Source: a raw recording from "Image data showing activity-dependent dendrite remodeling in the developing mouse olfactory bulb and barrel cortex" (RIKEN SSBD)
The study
The dataset concerns neuronal activity and dendrite remodeling in developing mice. In the first postnatal week, mitral cells prune their primary dendrites to a single glomerulus.

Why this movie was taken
It is one of several amyl acetate trials at P6, in control or OSN-TeNT pups. This is an OSN-TeNT pup: its olfactory sensory neurons express tetanus toxin light chain, which blocks transmitter release. In vivo two-photon imaging, GCaMP6f in mitral/tufted cells (dendrites; glomerular layer inferred). Left: fluorescence, grey, lightly smoothed, fixed contrast. Right: dF/F of the same field, black (0 or less) through purple and orange to pale yellow (0.3 or more), a proxy for calcium rises; baseline is a running 120 s median, so slow changes are suppressed. One plane, 509 x 509 µm, 1.99 µm per pixel; 465 frames, 1.288 s apart, each the mean of 3 scans, over 0 to 599 s. Odour (1/1000 per the archive, 1 in 100 per the file name) lasted some tens of seconds at unknown times; wakefulness is not recorded. No motion or bleaching correction: movement and focus drift change both panels; fine speckle is noise. Dendrite remodeling is not shown.

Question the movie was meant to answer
What calcium signals, if any, occur in mitral/tufted cells of an OSN-TeNT pup during an odour trial, and where and when?

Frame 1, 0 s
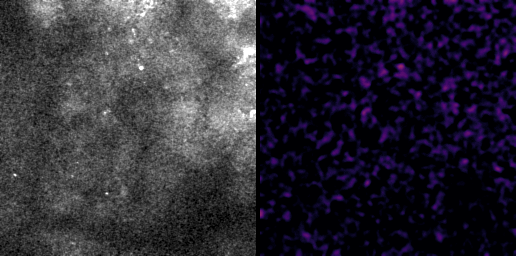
Mitral and tufted cells, the output neurons of the olfactory bulb, send primary dendrites into glomeruli, where olfactory sensory neuron axons carrying one receptor type release glutamate onto them. That input normally depolarises the tufts, calcium enters through glutamate receptors and voltage-gated channels, and GCaMP6f brightens. In this pup, tetanus toxin light chain should cleave VAMP2 in the sensory axons, so an odour could still excite the nose while little or no transmitter reaches the bulb. The amyl acetate trial therefore tests whether odour-driven calcium signals are lost. A second source of activity should survive the toxin: in other work on awake pups from P3 onward, mitral cells fire in glomerulus-sized patches that arise within the bulb through dendritic glutamate spillover and persist when the nostril is closed (PMC11873734). At P6 many of these cells have just finished pruning to one dendrite.

At this moment no single glomerulus is active, as far as one frame can tell: dF/F holds scattered speckle, somewhat dense over the brighter tissue, with no tuft-sized patch. The hazy patches of resting GCaMP6f, tens of micrometres across, are probably dendritic tufts within glomeruli, although their borders are indistinct. The very bright clumps and isolated spots need not be active; they could be strongly expressing or unhealthy cells, or autofluorescent material.

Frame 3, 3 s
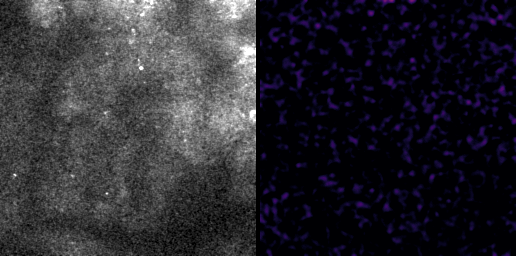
The mitral/tufted population stays quiet over these three seconds, with no glomerulus-sized patch of tufts brightening together. The dF/F speckle was somewhat denser and stronger at 0 s, mostly over the brighter tissue, and thinned by 1 to 3 s without outlining any tuft or dendrite, while fluorescence across the field fell by about 3%.

That small, unstructured decline could be the tail of a weak, widespread calcium rise that began before recording, since GCaMP6f signals fade within about a second or so. A settling of fluorescence as scanning starts is likelier, because other recordings in this dataset also open with a brief field-wide fall of a few per cent. Resting GCaMP6f keeps the same layout, and the brightest clumps and spots hold their places without a matching dF/F rise, which fits the view that they are not active cells. Because the odour time is unknown, this quiet says nothing yet about whether the toxin has silenced the sensory input.

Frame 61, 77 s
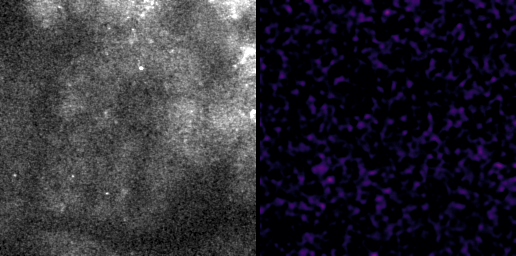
The mitral/tufted population still shows no calcium event that stands out from the noise. From 3 to 77 s no patch of tufts brightens as a unit: the strongest dF/F specks, including one beside the brightest tissue at 27 s, are smaller than a glomerulus and do not recur in the same place. The speckle is a little denser at 77 s, but it spreads over dim and bright tissue alike and follows no dendrite, so photon noise or a slight baseline offset explains it better than synchronous firing. Similar fluctuations come and go, which weakens my earlier suggestion that the opening decline was the tail of a calcium rise.

The tissue drifts sideways by less than a micrometre, so gross movement is not hiding a response. A tuft that brightened by about 30% for a few seconds would stand out here, and none does; weaker or single-cell firing could still be lost in the noise. Either odour has not yet arrived, or it arrived without driving a clear response here; these frames cannot say which.

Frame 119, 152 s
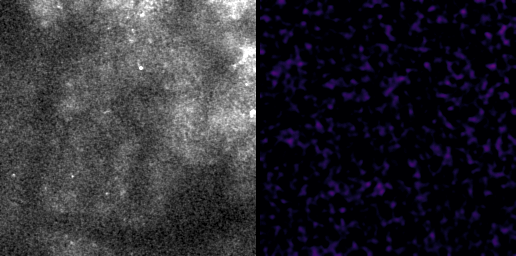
Mitral/tufted cells in view remain without a detectable calcium response from 77 to 152 s: no tuft-sized patch lights up and persists, and the denser dF/F speckle at 102 and 139 s is scattered across the field without outlining a glomerulus or dendrite.

The strongest local signal is a small dF/F spot at the border of the very bright clump, at the edge of the field, at 102 s. It lasts a single frame, about 1.3 s, and the same place is back at noise level in the frames on either side. A very brief calcium rise in one cell or process cannot be excluded, but noise or a slight shift at the clump's sharp, overexposed border is more likely. Even if real, it is confined to one spot, unlike the glomerulus-wide tuft activation expected from synchronous sensory input or from activity spreading within a glomerulus.

The tissue moves sideways by less than a micrometre, yet some isolated spots slowly brighten while others stay steady, which suggests a gradual change of focal plane. Without the odour time, this quiet still cannot be attributed to the toxin.

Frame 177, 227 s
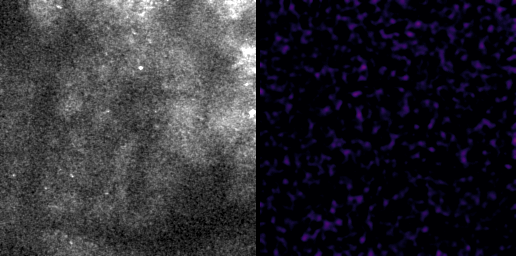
The mitral/tufted population shows no sustained or glomerulus-wide calcium response from 152 to 227 s. The nearest candidate is at 177 s, when dF/F becomes denser across the field and a few foci stand out. One is a patch about 30 µm across in the brighter tissue near the edge clump, and another is a smaller spot over a faint band of neuropil nearer the middle. Neither is evident at 165 or 190 s, and the patch itself lasts only one frame. A strong speck at the clump's border at 199 s is equally brief.

Part of a tuft could have fired briefly, perhaps from activity generated within the bulb. However, the whole field, dim tissue included, is a few per cent brighter from about 176 to 186 s, and the patch is no larger than the strongest noise in most frames, so a slight focus or brightness change plus noise is more likely. The weaker, scattered rise at 203 s, gone by 227 s, marks no tuft either.

The quiet is compatible with blocked sensory release, but without the odour time it does not demonstrate it.

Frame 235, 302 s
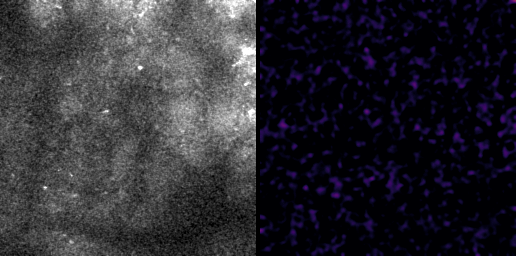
The mitral/tufted population again shows no clear glomerulus-wide calcium response. At 252 s, dF/F becomes denser across much of the field and gathers into a loose patch, a few tens of micrometres across, over the hazy neuropil near the edge clump. A smaller focus appears at 265 s in the same general area but about 50 µm away, at the field's margin, so the two are not one tuft staying active. The first patch is gone in the next frame.

A weak calcium rise in a tuft, perhaps from glutamate spillover or residual sensory input, could look like this. However, fluorescence over the whole field, dim tissue included, is slightly raised from about 245 to 268 s, and the patch is no stronger than the largest speck in an ordinary frame, so a small field-wide brightness change plus noise is more likely. Focus is also not stable: over this interval one isolated spot grows several-fold brighter than it was at the start of the recording while another fades, which fits a slow change of plane rather than activity. The candidate cannot be assigned to odour, and the surrounding quiet does not by itself show that the toxin blocked input.

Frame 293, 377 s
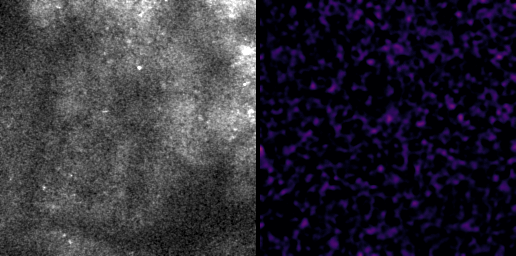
Mitral/tufted cells still show no sustained or glomerulus-wide calcium response from 302 to 377 s. Small dF/F foci, roughly 10 to 30 µm across, appear over the hazy neuropil at 340, 352 and 364 s, but each lies in a different place and is gone by the next view. Parts of separate tufts could be firing briefly through circuitry within the bulb, but these foci barely exceed the surrounding speckle, so noise is more likely. A very bright pinpoint in the dim tissue at 351 s lasts one frame, is only a couple of micrometres wide and marks no visible structure, so it is probably detector noise rather than a cell.

At 377 s dF/F becomes denser almost everywhere, including over the dimmest tissue, which points to a field-wide brightness or focus change rather than synchronous firing. The tissue keeps drifting sideways, by 1 to 2 µm over this interval, without a jump.

An odour lasting tens of seconds should span many of these frames, so a strong, sustained response in this interval is unlikely. A weak or sparse one could be missed, and whether odour was present remains unknown.

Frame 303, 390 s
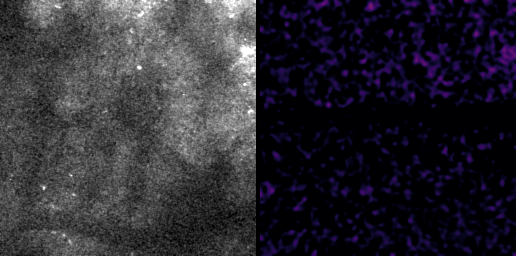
The mitral/tufted cells show no glomerulus-wide calcium response from 377 to 387 s, and then part of the field dims abruptly. The denser dF/F at 377 s has thinned by 380 s, and later foci do not persist together as a tuft. With views only 1 to 3 s apart, a strong response lasting several seconds should have shown here.

At 390 s, dF/F drops almost to nothing in a straight-edged band across the whole field and stays sparse below it. Inhibition would follow glomeruli or dendrites, whereas this cut crosses bright and dim tissue alike. Fluorescence in the band falls by up to 23%, a little more on the clump's side, while the tissue keeps its sideways position to within about 0.3 µm. That fits a momentary loss of light, or a brief displacement in depth, during line scanning. The short central process looks fainter because it lies within the band. The pup may have stirred, but its behaviour is not recorded and the frames show no sideways jolt.

A patch roughly 30 µm across beside the edge clump strengthens at 390 s, just above the band, but one frame beside that sharp border is not secure evidence of firing.

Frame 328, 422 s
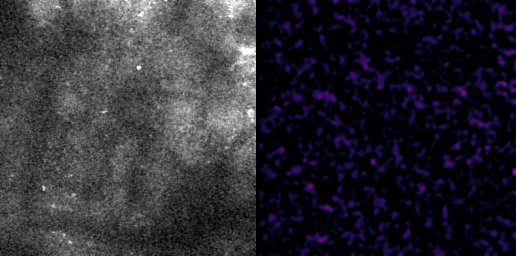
The mitral/tufted cells show no glomerulus-wide calcium response from 390 to 422 s, but the field does not regain its earlier brightness. The straight-edged dF/F band is gone in the next frame, yet fluorescence everywhere falls about 7% below its level before 390 s, and only part of that returns: by 400 to 422 s the field is still about 5% dimmer. dF/F recovers more than the cells do because the running baseline also adjusts. The short central process is visible again just after 390 s, so its loss was part of the band and not a change in the dendrite. The patch beside the edge clump is gone too.

dF/F is sparse just after 390 s and grows denser, unevenly, to 422 s, but over dim tissue as well as neuropil and without gathering into a tuft. The fall and partial recovery reach every tissue alike, which favours a change in light or focal depth over inhibition, although a weak, diffuse calcium change cannot be excluded. A strong tuft response lasting tens of seconds should have been seen; whether odour was present is still unknown.

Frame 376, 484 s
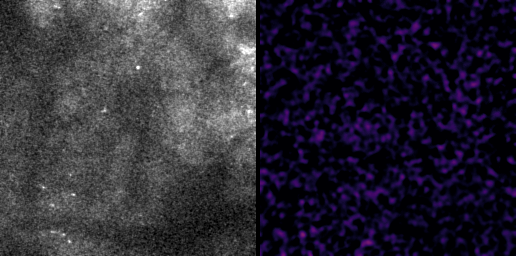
The mitral/tufted cells still show no clear glomerulus-wide calcium response from 422 to 484 s. A focus up to about 30 µm across appears over the hazy neuropil near the edge clump at 453 s, and part of a tuft could have fired briefly there, but it lasts one frame and is no stronger than ordinary noise peaks. The strongest dF/F specks are single-frame pinpoints, one at the field's margin at 431 s and one over brighter tissue at 444 s. The second is a few micrometres wide and vanishes within 1.3 s; detector noise is the likeliest source, although a brief event in one small process cannot be excluded.

dF/F becomes denser overall by 474 and 484 s, but the cells are not brightening to match. Fluorescence is about 8% below its level before 390 s and, beside the clump, has fallen a further 9% since 422 s, so the running baseline is falling and makes steady tissue look raised. At 484 s dF/F loosely gathers near the short central process, but dim tissue brightens too. Several spots wax or wane over the minute, which suggests a slow change in the plane sampled rather than dendrite remodeling. Weak diffuse activity cannot be excluded.

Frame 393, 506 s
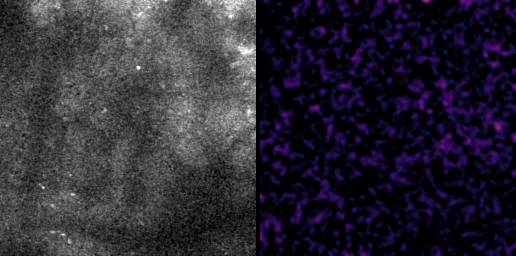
The mitral/tufted cells remain without a clear glomerulus-wide calcium response from 484 to 506 s, and their fluorescence is falling. The denser dF/F at 484 s has thinned by 488 s, and a loose gathering at 496 s has dispersed by 498 s, so neither was sustained.

At 506 s, dF/F rises unevenly over the brighter neuropil between the field's centre and the edge clump, with a small, stronger focus nearer the field's edge, below the clump. Calcium entry should raise fluorescence there, but the same neuropil loses about 5% between 484 and 506 s while the tissue far from the clump loses slightly less. The running baseline is sinking fastest on the clump's side, so the apparent regional rise comes mostly from that and not from firing. The small focus is only a few per cent above the frames before it. Weak firing in part of a tuft, through circuitry within the bulb or residual sensory input, cannot be excluded, but it needs a rise in fluorescence itself that persists in the same tissue; the odour time remains unknown.

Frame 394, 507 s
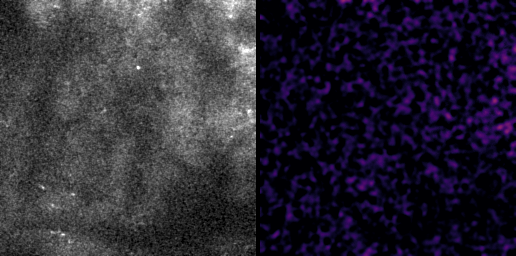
Mitral/tufted tufts near the edge of the field, below the bright clump, look more active in dF/F, but their fluorescence gives little support for calcium entry. The small focus seen there at 506 s is followed at 507 s by a patch about 35 µm across that overlaps it, with further foci in the neighbouring neuropil and up alongside the clump. In the fluorescence itself the patch gains only a few per cent for one frame, within the usual noise, on tissue that is otherwise getting dimmer.

The dF/F excess sits where fluorescence, and with it the running baseline, is falling fastest, which would make that side of the field look raised without any firing. dF/F over the dim tissue below stays sparse, and the rise nearer the field's centre has become more scattered. Synchronous firing of part of a tuft, through circuitry within the bulb or residual sensory input, remains possible but is not the simplest reading. Two consecutive frames are not proof and cannot be linked to odour.

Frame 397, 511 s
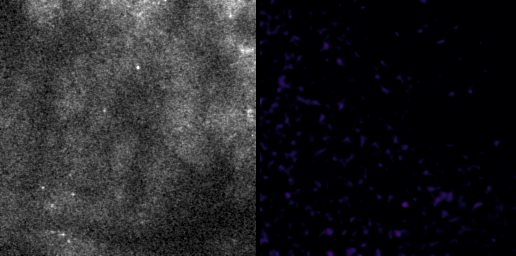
The possible calcium rise in tufts near the field's edge does not develop into a glomerulus-wide response, and then the whole field loses light. The patch below the clump has broken up by 509 s. Scattered foci remain in the neighbouring neuropil and alongside the clump to 510 s, but their strongest points keep shifting rather than filling a tuft.

At 510 s, a straight-edged strip at the last-scanned margin of the field loses up to 29% of its fluorescence, and by 511 s the loss, about 12% overall, covers the whole field. It is steepest on the clump's side and slight at the far side, a smooth gradient that ignores tufts and dim tissue alike. Ending calcium entry would let tufts return to baseline, but would not cut a straight edge or suppress dim tissue too. The tissue does not jump sideways, and most isolated spots fade about as much as the haze around them, so a loss of light reaching or leaving the tissue is likelier than inhibition or a sideways movement. A brief shift in depth could contribute, and its cause is not recorded. Weak firing beforehand remains possible, but unsupported.

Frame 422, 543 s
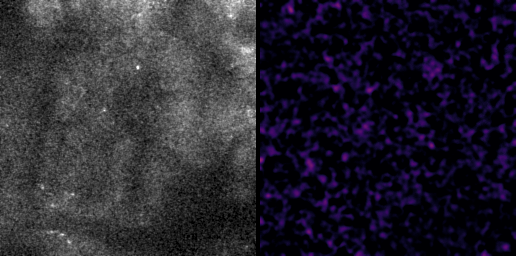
The mitral/tufted cells return to scattered, low dF/F after the abrupt loss at 511 s and show no sustained glomerulus-wide calcium response through 543 s. Speckle is back across most of the field by 516 s, but fluorescence regains only part of what it lost and stays about a tenth below its level at 506 s, falling again by 540 s. The apparent recovery is therefore mostly the running baseline catching up with dimmer tissue. A strong small spot at the edge clump at 516 s lasts one frame; a cell or process could have fired there, but the spot lies at the clump's bright, sharp border, where noise or slight movement is more likely.

At 543 s, dF/F becomes denser over dim and bright tissue alike, with a field-wide gain of about 3%. Within it, a compact patch nearly 40 µm across brightens by nearly a fifth over the neuropil between the field's centre and the clump. It is the most tuft-like rise so far, and a brief burst in part of a glomerulus is possible, but it was absent in the frame before and needs to persist to be convincing. Nothing ties it to odour.

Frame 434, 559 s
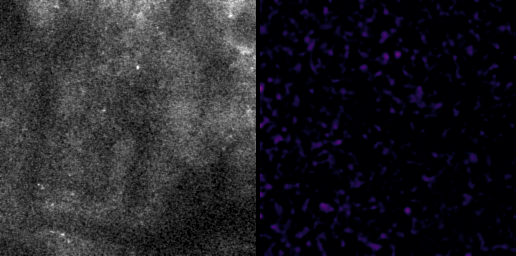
The mitral/tufted cells show no sustained or glomerulus-wide calcium response from 543 to 559 s. The compact patch between the field's centre and the edge clump is gone within one frame, by 545 s, so it failed the persistence test I set. GCaMP6f could fade in about that time after a single brief burst in part of a tuft, so such a burst remains possible, but one isolated frame on a field-wide rise does not establish it. A bright pinpoint far from the clump at 545 s, only a few micrometres wide and also one frame long, is probably detector noise.

At 549 s, a loose, branching group of foci appears over the neuropil below the clump, but it has dispersed by 551 s, fills no tuft and is no stronger than ordinary noise.

dF/F then thins unevenly to 559 s, more on the clump's side, over neuropil and dim tissue alike. Fluorescence is also still sinking, faster on that side, so continuing loss of light or focus explains the thinning better than inhibition. An odour response lasting tens of seconds is unlikely here, but the odour time remains unknown.

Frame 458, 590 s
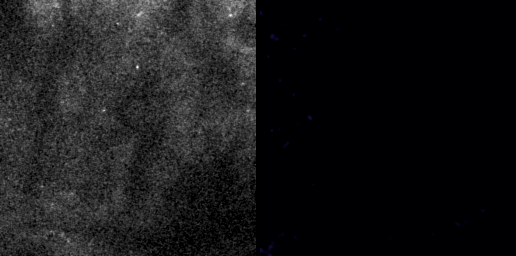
The mitral/tufted cells show no glomerulus-wide calcium rise from 559 to 590 s, and at 577 s the field dims abruptly and goes on dimming. Up to 574 s, dF/F holds only shifting specks. The brightest, at 560 s at the edge of the dim tissue, is a one-frame pinpoint a couple of micrometres wide with no structure beneath it, so detector noise is likelier than a cell.

Fluorescence drops about 12% at 577 s and by 590 s is some 30% below its level at 576 s, which leaves dF/F almost empty. Resting GCaMP6f fades over the hazy neuropil and the dim tissue alike, most on the clump's side. Several isolated spots, including the short central process, fade in step with the field and nothing jumps sideways, so loss of light is the best explanation, perhaps through failing optical contact above the bulb. The central spot stays bright mainly because it exceeds the display's upper limit. Slow focus drift may contribute. Widespread inhibition or a fall in resting calcium cannot be excluded, but the loss follows no tuft.

A weak calcium rise could now be hidden below baseline, so this last silence is poor evidence for blocked sensory input.

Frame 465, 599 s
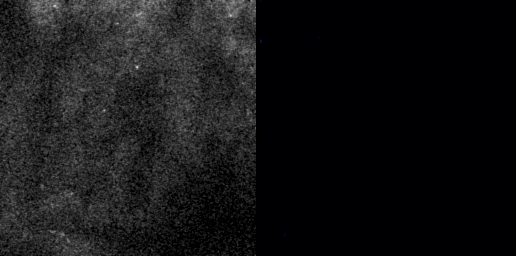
The mitral/tufted cells end the recording without a detectable calcium rise, and fluorescence keeps sinking, by about another 15% from 590 to 599 s. Only tiny dF/F specks remain, and none recurs as a tuft. The hazy neuropil keeps its layout at about two-fifths of the brightness the field had before 390 s, and tissue beside the edge clump at about a fifth, while the far side keeps more than half. That gradient, shared by tufts and dim tissue, fits progressive light loss, with some slow drift of plane, better than inhibition. Because the baseline includes earlier, brighter tissue, modest firing could remain hidden below zero.

No candidate filled a glomerulus-sized tuft and persisted, which argues against a strong, sustained odour response before the field dimmed. Blocked sensory release could explain a missing odour response, but not the wider quiet: in other work, pups from P3 onward show glomerulus-sized patches of activity that arise within the bulb and do not need the nose (PMC11873734), and another P6 OSN-TeNT pup in this dataset shows large bursts filling whole tufts. Brain state, low sensitivity or the focal plane may therefore have kept these cells quiet or hidden. Without the odour time or a matched control, the silence cannot be assigned to the toxin.

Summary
Mitral and tufted cells normally receive glutamate from olfactory sensory axons in glomeruli, where synchronous input raises calcium through whole dendritic tufts. In this pup, tetanus toxin should block that release, leaving any residual input and the activity that the bulb generates itself. From 0 to 387 s the cells showed only scattered dF/F specks and weak foci lasting single frames (102, 177, 252 s), none filling a tuft and persisting. Straight-edged losses at 390 and 510 to 511 s crossed all tissue without a sideways jump. dF/F came back within seconds, but fluorescence recovered only partly. The raised dF/F near the edge clump at 506 to 510 s arose while that tissue was getting dimmer, so it was mostly a falling baseline. A patch nearly 40 µm across at 543 s brightened by nearly a fifth for one frame. A further drop at 577 s led to steady dimming, to about 40% of the earlier fluorescence by 599 s, steepest beside the clump and most simply explained by light loss. The tissue also drifted slowly, with a persistent central spot ending about 8 µm from its starting place.

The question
The movie answers this partly. No secure calcium signal was found in the mitral/tufted cells in any frame. A tuft brightening by about 30% for a few seconds would have stood out over most of the recording, so a strong, sustained odour response is unlikely before 577 s. The 0, 227 and 422 s frames show the usual scattered speckle. The least weak candidate, at 543 s between the field's centre and the edge clump, lasted one frame. The last 20 s are uninformative: at 599 s the tissue is dim and dF/F nearly empty. The result is compatible with blocked release but does not demonstrate it, because odour time and a matched control are missing. The cells also lack the glomerulus-sized patches of activity that other work finds from P3 onward, which arise within the bulb and persist without sensory input (PMC11873734). Blocked sensory release alone would not remove those.

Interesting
1. Another P6 OSN-TeNT pup in this dataset, recorded on a different day, shows repeated large bursts filling whole tufts and their dendrites, whereas two recordings from another pup of this date are also quiet. Activity can therefore survive the toxin, and the silence here may reflect brain state, weak expression, depth or the preparation. Confidence is moderate that the toxin alone is not the cause. Recording wakefulness, and showing that these tufts respond to direct stimulation, would test it.

2. The losses at 390, 511 and 577 s form one decline, graded across the field, that began near 390 s. I am fairly confident that light loss dominates the later steps, though small changes of depth or twitches of the pup could have triggered them. A calcium-insensitive marker, video and a check of the optical contact would separate these.

3. The very bright clump and isolated spots showed no secure calcium rise, but several spots brightened or faded over minutes, as expected if the focal plane was drifting past them. They may be unhealthy, strongly expressing cells or autofluorescent material; confidence is low. Spectral imaging, cell-type staining and a depolarising stimulus would separate these.

